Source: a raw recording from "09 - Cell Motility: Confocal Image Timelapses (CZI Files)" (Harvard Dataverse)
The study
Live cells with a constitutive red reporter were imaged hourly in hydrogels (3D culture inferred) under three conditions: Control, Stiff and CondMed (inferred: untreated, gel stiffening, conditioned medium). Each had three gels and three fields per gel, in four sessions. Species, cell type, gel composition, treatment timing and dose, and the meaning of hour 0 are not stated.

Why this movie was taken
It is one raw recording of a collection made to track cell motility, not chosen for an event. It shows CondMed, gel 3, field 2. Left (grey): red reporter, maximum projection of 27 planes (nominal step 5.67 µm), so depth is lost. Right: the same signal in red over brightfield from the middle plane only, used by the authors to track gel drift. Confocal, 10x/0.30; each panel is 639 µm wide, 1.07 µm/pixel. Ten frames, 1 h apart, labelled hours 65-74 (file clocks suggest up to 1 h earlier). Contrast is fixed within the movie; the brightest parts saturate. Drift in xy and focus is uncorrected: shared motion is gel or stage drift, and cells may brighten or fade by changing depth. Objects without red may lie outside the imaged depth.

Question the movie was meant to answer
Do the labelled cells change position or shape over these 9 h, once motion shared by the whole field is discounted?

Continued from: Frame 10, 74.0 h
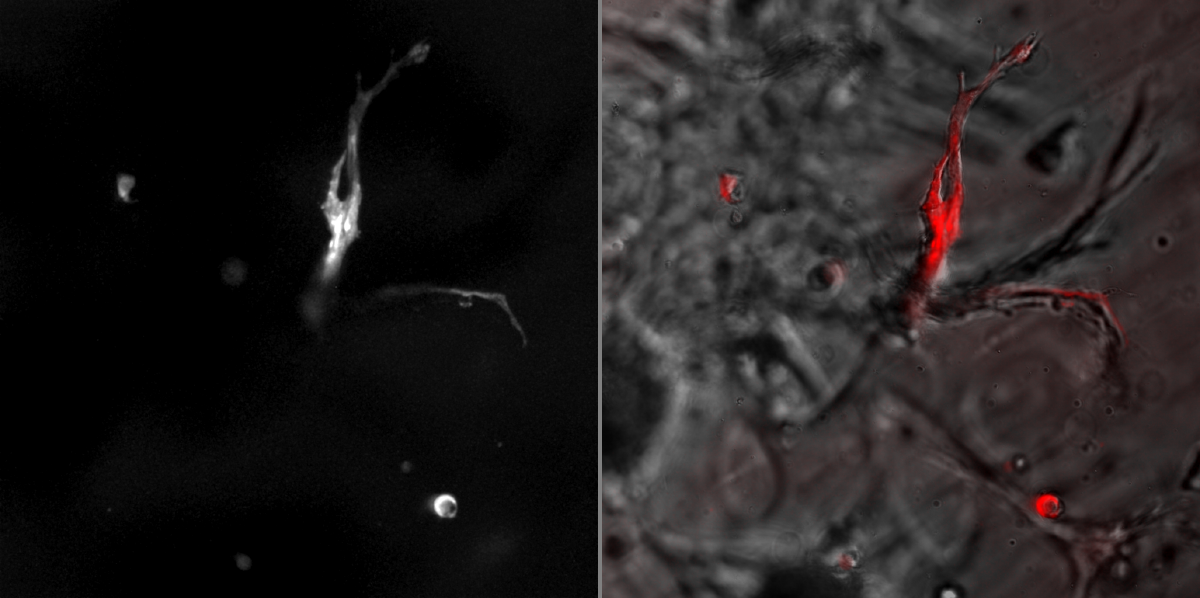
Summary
Labelled cells in this hydrogel, probably in 3D, are already fully spread at 65 h and stay anchored through 74 h. In 3D collagen, adhesions last when myosin pulling is balanced against matrix stiffness [PMC4643399]; a stable outline here suggests, but does not prove, such a balance. The long arm keeps its fork, gap and tip, and the thinner process keeps its bend. The field shifts about 26 µm by 67 h and about 8 µm afterward, with widely separated cells moving together; another field of the same gel makes nearly the same early shift, so gel or stage drift dominates. The arm's activity is limited to two fine side spikes present from the start. The one at its bend is a stub at 65-67 h, about 25-28 µm at 68-72 h, 13 µm at 73 h and 26 µm at 74 h; the one behind the tip is about 23 µm at 67 h, roughly 10-13 µm at 68-72 h and over 20 µm at 73-74 h. The base, the start of the thinner process and the nearest rounded cell all fade strongly while the far-left cell brightens about threefold, so slow depth change is the likely cause. The ring-like cell changes internal pattern, and the far-left cell becomes angular and shows a thin tail at 74 h. Unlabelled material left of the base rearranges most between 66 and 69 h, then settles, while a dark area at far left spreads from 70 h.

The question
No labelled cell clearly changes position once shared motion is removed. Between 65 and 74 h the arm's tip, the thinner process's end and the rounded cells all shift about 30-39 µm in the same direction, leaving differences of only a few micrometres; the largest belongs to the dim rounded cell near the base, whose brightfield outline moves with the field. Large-scale shape is also stable, but small-scale shape is not: the two spikes lengthen and shorten, often in opposite directions, and the far-left cell's outline changes. The movie therefore answers clearly for sideways migration and only partly for shape, because projection hides depth and hourly frames miss faster protrusion. Stillness is not special to this condition: in one control field a large branched cell also keeps its form. In another control field, however, a process splits into a two-pronged fork from about 70 h and some rounded cells shift 7-9 µm. A few fields cannot show whether conditioned medium changes motility.

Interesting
1. The two arm spikes change length from fixed sites while the arm holds still: at 68 h the bend spike extends as the other shortens, and at 73 h the reverse. Opposite changes argue against a brightness effect, with moderate confidence; filopodium-like probing is the likely reading. Imaging every minute with an actin label would test this.

2. Unlabelled material left of the base rearranges while nearby labelled cells stay still. A straight pale band appears at 69 h, breaks at 70 h and lies on the same line from 71 to 74 h, which suggests a lasting structure briefly obscured. Motile unlabelled cells at another depth could explain it, with low to moderate confidence. A whole-population live dye and brightfield z-stacks every few minutes would test this.

3. The ring-like rounded cell goes from a ring with a notched side (65 h) to a fuller ring (70 h), then a crescent (73-74 h). It may be turning, or moving a reporter-poor compartment such as a vacuole. The change is fairly certain, its cause is not. Individual z-planes at higher magnification, with nuclear and viability dyes, would test this.

4. The arm's split and rejoined strands persist from 65 to 74 h, and unlabelled strands run close beside the thinner process. The arm could be two touching cells or one cell around an obstacle; confidence is low. Membrane, nuclear and matrix labels would separate these.

